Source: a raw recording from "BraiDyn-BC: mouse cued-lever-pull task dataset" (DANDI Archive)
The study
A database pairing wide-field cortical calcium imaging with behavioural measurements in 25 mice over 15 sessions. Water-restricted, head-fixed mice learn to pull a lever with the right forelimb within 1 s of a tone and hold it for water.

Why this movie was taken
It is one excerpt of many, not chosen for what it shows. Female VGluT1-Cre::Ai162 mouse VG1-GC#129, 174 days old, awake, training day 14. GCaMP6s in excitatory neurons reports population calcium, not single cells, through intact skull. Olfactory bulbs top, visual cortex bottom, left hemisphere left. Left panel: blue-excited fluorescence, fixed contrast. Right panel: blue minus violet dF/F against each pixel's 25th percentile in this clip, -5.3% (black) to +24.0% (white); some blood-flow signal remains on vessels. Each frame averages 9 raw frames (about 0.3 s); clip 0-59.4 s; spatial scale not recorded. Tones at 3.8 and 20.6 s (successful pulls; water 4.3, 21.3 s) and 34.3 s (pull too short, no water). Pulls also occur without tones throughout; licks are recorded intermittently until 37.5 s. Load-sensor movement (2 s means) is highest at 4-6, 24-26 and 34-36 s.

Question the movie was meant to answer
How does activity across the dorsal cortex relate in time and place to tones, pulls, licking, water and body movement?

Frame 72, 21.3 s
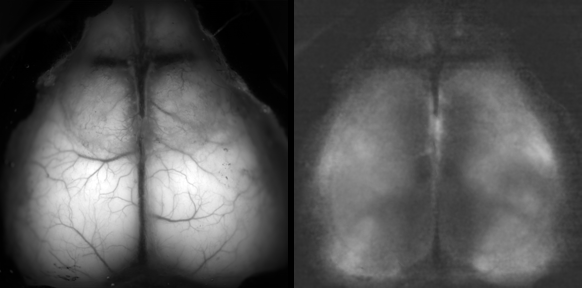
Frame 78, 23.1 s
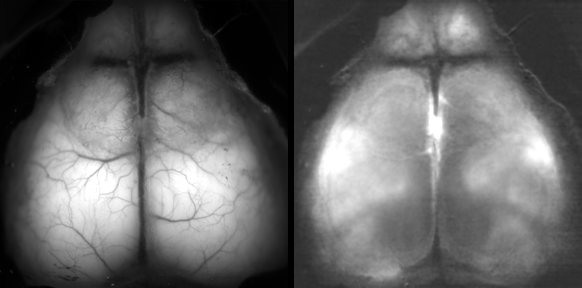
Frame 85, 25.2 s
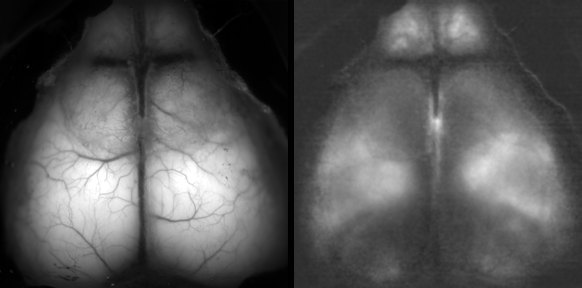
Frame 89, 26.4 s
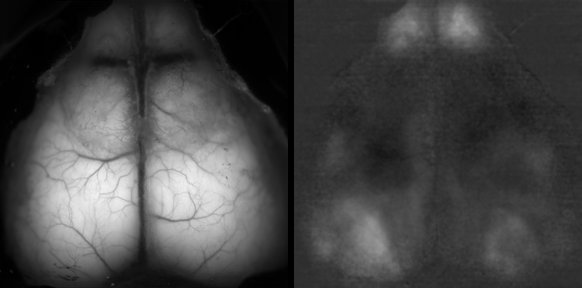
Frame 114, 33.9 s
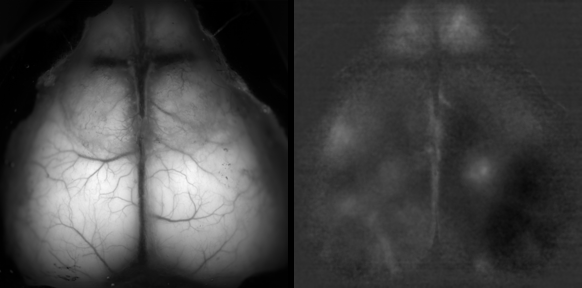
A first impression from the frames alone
A midline-high, limb-low state precedes several self-initiated pulls and then reverses. Seen: at 16.8, 45.6-46.5, 52.5 and 57.3 s retrosplenial and medial frontal cortex are raised while the limb areas are low. An uncued pull begins within about 1-2 s (16.9, 47.3, 53.4, 57.5 s), and limb cortex then fills in or becomes focally active. Established: cortical activity can change before self-initiated lever pulls. Inference: this may be a gating or transition state from rest to action, with focal holding-down of limb cortex, rather than a general arousal rise, because limb cortex moves the opposite way. Several pulls in the clip lack it, and the lead was weak or absent in other sessions of this mouse.

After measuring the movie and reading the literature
Midline-bright, limb-dark cortex pattern during quiet moments
In this mouse a band of cortex along the midline was sometimes bright while the limb areas were dark; in this one-minute clip 6 of 7 clear episodes ended at a lever pull, but only 5 of 16 uncued pulls followed one, and in the same mouse's other recordings the pattern also came before tone-triggered pulls or before no pull at all, so it looks more like a low-movement state than a signal that starts self-chosen pulls.

At several moments in this minute retrosplenial cortex and the medial part of secondary motor cortex brighten on both sides while limb cortex is dark. The contrast is real: seven episodes stand out, image shifts stay below 0.05 pixel, and the uncorrected blue signal gives nearly the same index, r=0.94. But the below-baseline limb value is partly made by blood-flow subtraction; in blue alone limb cortex sits near baseline. 'Limb idle' is safe; 'limb held down' is not.

What cannot be tested comes first: without face or paw video, pupil, unaveraged frames or perturbation, cause and mechanism are open, and body movement is known only as 2 s means.

The link to pulls is half right. Six of seven episodes end at a pull (null 2.0; p=0.003 or less). The lead is weak: episodes are followed by a pull within 2 s no more than chance, and 11 of 16 uncued pulls lack the state. The pre-pull index exceeds shifted times over the whole clip, but in the quiet part the evidence is marginal (p=0.07 corrected, 0.044 blue) and neither midline nor limb signal is significant alone. The orderly averaged sequence uses selected pulls.

Other recordings of the same mouse hold the same map: r=0.90 on day 10, giving way at a tone and cued pull, and r=0.84 at rest with no pull for almost 6 s. On day 10, 4 of 7 episodes end at a pull (p=0.002), three of them cued; at rest 1 of 7 do, and 0 of 12 rest pulls are preceded by it. So it is not specific to self-chosen pulls.

I prefer a low-movement waiting pattern whose limb part reverses when movement starts, about 55%. The map weakens with load-sensor movement in three of three sessions of this mouse. Three results go against this: midline activity alone is not higher in still periods, so stillness explains the limb half and not the midline rise; within quiet bins the relation holds only in the main clip; and at rest the episodes do not end at movement more than chance. A preparatory role (15%) or early movement (15%) remains possible.

In the parts I read, the source paper does not describe the pattern; its Fig 7 caption covers pull-aligned maps. The nearest paper is PMC9671502: a negative limb and motor phase, with less movement, seconds before self-initiated pulls. New here is only the combined midline-up, limb-idle map ending at pulls, in one minute of one mouse.

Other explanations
(a) Preparatory or gating state for self-initiated pulls, about 15%. For: 6 of 7 endings at pulls; pre-pull index and template above null in the main clip. Against: start-to-pull lead at chance and 11 of 16 uncued pulls without it; 0 of 12 uncued rest pulls with template r>0.5 beforehand; appears before cued pulls and without pulls. 
(b) Early part of a movement (face, posture, forelimb) before the lever threshold, about 15%. For: source paper says forepaw and nose moved before lever-pull onset in its example session; RSC/M2 rise about 0.9 s before the selected pulls. Against: one episode lasts 2.4 s and template falls with load. Video not available. 
(c) RSC burst of drowsy or ripple-rich quiet wake unrelated to pulls, with chance or posture-related alignment, about 10%. Untestable here. 
(d) Blood-flow subtraction, averaging or motion as the full cause, about 5%. Subtraction deepens the limb dip but blue-only index agrees at r=0.94.

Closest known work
Nearest: PMC9671502 (Mitelut 2022; opened, passages read). Same - head-fixed mice, wide-field calcium, self-initiated lever pulls preceded by a negative (inhibitory) motor/limb phase from about 5 s before, less body movement beforehand, limb cortex most informative. Differs - uncued lockout task, six mice, many sessions; passages read give no midline-high/limb-low map. Left as new: only the combined map (RSC plus medial M2 up, limb idle) and its ending at pulls in this clip. 
PMC12871110 (opened, passages): recurring motifs including retrosplenial bursts, and activity before spontaneous forepaw movement; genotype study, no midline/limb reversal at pulls. 
PMC9876570 (opened, passages): awake ripples in motionless periods, EMG falls before and rises after, pre-ripple voltage rise strongest in agranular RSC; ripple-aligned, followed by RSC deactivation. 
PMC10120783 (opened, passages): M2 in spontaneous locomotion starts; no RSC/limb opposition in passages read. 
PMC11116703 (opened, passages): retrosplenial components most frequent in deep anaesthesia, fewer awake. 
PMC7332290 opened, not informative. PMC7096182, PMC4791429: search abstracts only.

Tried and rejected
Motion and repeated frames rejected. Pure blood-flow origin rejected by the blue-only index, though the limb dip is partly subtraction-made. 9-raw-frame averaging and slow GCaMP6s blur order below about 0.3 s, so leads of one frame are not trusted; per-clip 25th-percentile baselines shift the zero, so only relative change was used. The six-pull average chose pulls that follow episodes, so it illustrates and does not test. ROIs and template were defined on the main clip, so its own template statistics are partly circular. RSC leading limb as a general rule rejected: cross-correlation only 0.25 at +0.6 s in the main clip, peak at 0 to +0.3 s in the other mice. RSC-limb anticorrelation rejected: r=0.09 in the main clip, 0.77-0.84 in the other three mice. First reader's 'weak or absent in other sessions' fits the pre-uncued-pull lead but not the pattern itself.

